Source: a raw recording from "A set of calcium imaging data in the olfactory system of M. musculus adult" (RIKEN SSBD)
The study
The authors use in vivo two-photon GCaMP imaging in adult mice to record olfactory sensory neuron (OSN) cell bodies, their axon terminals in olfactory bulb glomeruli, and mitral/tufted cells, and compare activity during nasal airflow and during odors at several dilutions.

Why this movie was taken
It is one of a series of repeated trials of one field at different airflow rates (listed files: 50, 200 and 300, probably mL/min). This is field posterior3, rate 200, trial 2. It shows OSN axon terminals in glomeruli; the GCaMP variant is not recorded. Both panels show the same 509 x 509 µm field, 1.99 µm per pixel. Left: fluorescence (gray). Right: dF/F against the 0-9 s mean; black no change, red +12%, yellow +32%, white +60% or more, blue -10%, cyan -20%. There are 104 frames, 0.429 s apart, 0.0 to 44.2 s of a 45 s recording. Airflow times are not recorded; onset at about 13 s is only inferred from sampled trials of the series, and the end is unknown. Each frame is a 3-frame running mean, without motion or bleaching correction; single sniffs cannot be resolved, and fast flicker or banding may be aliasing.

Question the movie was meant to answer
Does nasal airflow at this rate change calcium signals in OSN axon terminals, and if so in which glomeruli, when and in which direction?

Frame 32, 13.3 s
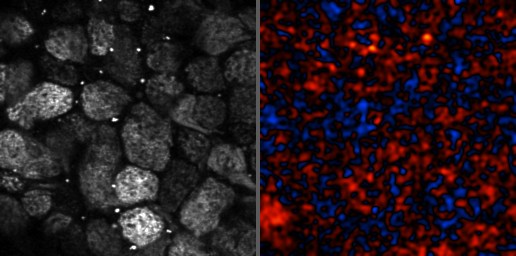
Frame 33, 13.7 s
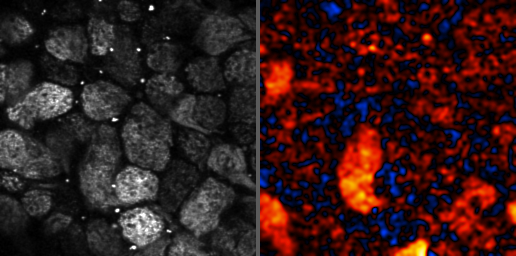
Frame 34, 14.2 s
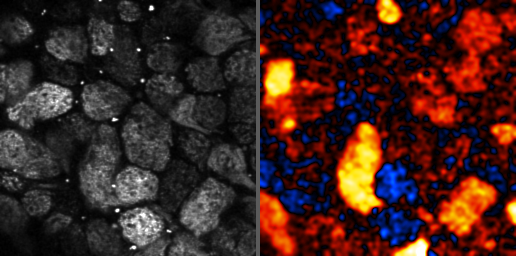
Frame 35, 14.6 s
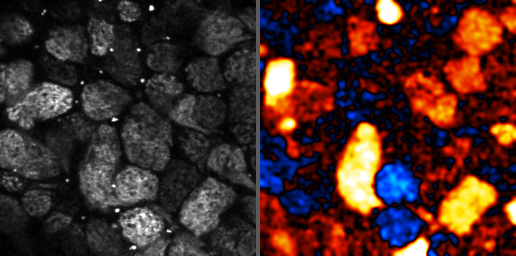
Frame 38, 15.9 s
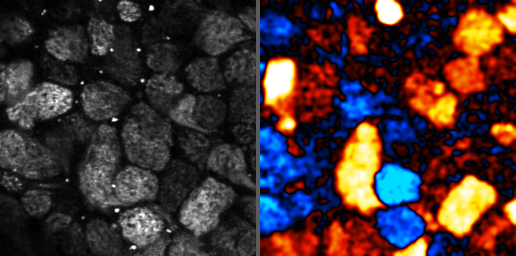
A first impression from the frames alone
First responder reverses from brief excitation to deep suppression. Frames: this glomerulus leads the field at 13.3 s, peaks by about 14.2 s, is near baseline at 14.6 s, about -14% by 15.9 s, and later reaches the -20% limit, recovering only after about 28 s. The notes report both phases in repeat trials, and a maintained rise without a fall at rate 50. Inference: one receptor channel may change response sign with time and flow rate. That would fit fast mechanical excitation followed by inhibition, by depolarization block of its OSNs, or by loss of tonic odor drive. A simple adapting response would return to baseline, not cross it.

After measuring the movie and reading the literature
Strong airflow briefly excites, then silences, one glomerulus
In one spot of one mouse's smell centre, nerve-ending calcium rose for about a second and then fell far below rest in all five strong-airflow recordings examined, but stayed raised in the single gentle-airflow recording.

What cannot be settled comes first. The dependence on flow rests on one rate-50 trial, and no data here test the cause: no cell bodies, drugs, z-stack or flow log.

What is seen: in the lower-left corner glomerulus of one field, axon-terminal calcium rises for about a second at flow onset and then sinks far below rest until about 24 s, in 5 of 5 high-flow trials examined. In the main movie the rise is 18 and the fall 30 baseline SD. The 3-frame mean can blur the onset but cannot make the fall; clipping is negligible and motion small.

The reader's account needs two corrections. A separate dim lobe below starts in the same frame in 4 of 5 high-flow trials and one frame earlier in 1, so the corner glomerulus does not lead alone. That lobe stays excited, while the upper unit does both phases across 99-100% of its pixels.

In the one rate-50 trial the glomerulus stays raised and has the largest relative response in the field, though another rises slightly more in raw counts. In the five high-flow trials its peak and plateau are nearly constant while its baseline varies twofold (CVs 0.07, 0.06 and 0.26). The 50 and 300 trials start at similar levels and end on opposite sides of them.

I favour overdrive of flow-sensitive neurons, followed by loss of firing through depolarization-type block or deep adaptation, at about 45%. Slow recovery, slower than four purely suppressed glomeruli in 5 of 5 trials, fits. Three measurements go against it. There is no clear rebound at offset. The peak at 50 is as high as at 200-300, so stronger drive is not shown. And the plateau lies close to background haze, so its constancy may be partly trivial.

The main rival, presynaptic inhibition, stands at about 30%. Several glomeruli, including the adjacent lobe, are strongly excited only at high flow and could recruit it. General suppression is not enough, because the bright glomerulus falls equally at 50. Odor puff and washout is less likely, as the fall is no faster at 300.

The kind of event is known. In the nearest paper opened, PMC7198493, mechanical puffs excite and then silence OMP-knockout olfactory neurons, while heterozygous ones keep firing. This mouse's genotype is not recorded. What is left as new is the sequence in one glomerulus in vivo and its absence in one low-flow trial. The likely source paper was not readable, and the file name suggests its Figure 1D may plot this response. Repeated rate-50 and intermediate trials are the first test needed.

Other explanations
1. Presynaptic (GABA-B/D2) inhibition recruited by strong flow: about 30%.
For: other resting-active glomeruli fall at about the same time, and the adjacent lower lobe is strongly excited at 200/300 but weakly and briefly at 50, as are the square and rectangular glomeruli. That pattern fits inhibition recruited only at high flow.
Against: the bright glomerulus falls as much at 50 (to 0.58) as in the high-flow trials (0.56-0.61), so general suppression is not enough. The lower lobe is back at baseline within 2-3 s of offset while the corner stays low, although GABA-B effects can be slow. One opened paper calls GABA-B reduction largely intraglomerular. Not tested: needs a blocker.

2. Odor puff at onset, then clean-air washout of tonic odor: about 15%.
Against: the fall is no faster at 300 than at 200 (tau 1.73 vs 1.24-1.76 s, one 300 trial), and at 50 the bright tonic glomerulus falls while this one stays up. Needs a flow and odor log.

3. Two receptor units overlapping in depth: about 7%.
Against: 99-100% of ROI pixels rise then fall in 5 of 5, but smoothing and axial blur could mix units. No z-stack, so the reader's refuting test cannot be run.

4. Motion, focus, bleaching, display or averaging: about 3%. See observation details.

5. Adaptation simply back to baseline: rejected in 5 of 5, as the signal goes below baseline.

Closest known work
Nearest opened: PMC7198493.
Same: mechanical puffs excite OMP-knockout olfactory neurons for 1.7 s, then suppress firing for 4.7 s; repeated puffs silence them from soon after onset to the end.
Differs: single-neuron recording with fluid puffs, OMP-null; heterozygous neurons kept firing. Left as new here: the sequence at OSN terminals of one glomerulus in vivo, and its absence in one low-flow trial.

Also opened:
- PMC13116878: basal glomerular activity depends on OSN spiking and airflow; no biphasic flow response in the passages read.
- PMC6768483: odor-tube pressure excites lateral and mildly suppresses dorsal bulb input; no reversal within one glomerulus in the passage read.
- PMC4585128: peripheral adaptation lowers odor responses; cites Lecoq 2009 for fast adaptation to strong odor. Odor, not airflow.
- PMC7335155: inhibitory OSN responses and mixture suppression; odor.
- PMC12506969: airflow discrimination and bulb inhibition; no OSN reversal in the passages read.
- PMC7073388: odor responses; no match.

Not readable: PMC6666444 (Lecoq 2009), PMC4299258 (Connelly 2015), PMC6596515 (Wu 2017).

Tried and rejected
- Rise as spill from the lower lobe: made unlikely by pixelwise rise and fall and by 50_1, where the upper unit rises strongly and the lower weakly.
- Between-trial field shift as the source of the varying baseline: realigned inset ROIs still give CV 0.26.
- Clipping or running-mean artefact: not found.
- Generic field behaviour: a biphasic mask finds this unit in 5 of 5 high-flow trials; the only other repeated component over 60 px is an edge patch near y50, x3 in 3 of 5, so it is not strictly unique.
- 'Weaker suppression at 300': percentage depth is smaller, but the plateau in counts is the same.
- Tests that could not be run: more rate-50 trials, z-stack, somata, GABA-B block, flow or odor log.
- Diverging exponential fits for other ROIs are not used.
- Corrected from my first draft: shift limit, pre-onset drift, and the lead over other glomeruli.

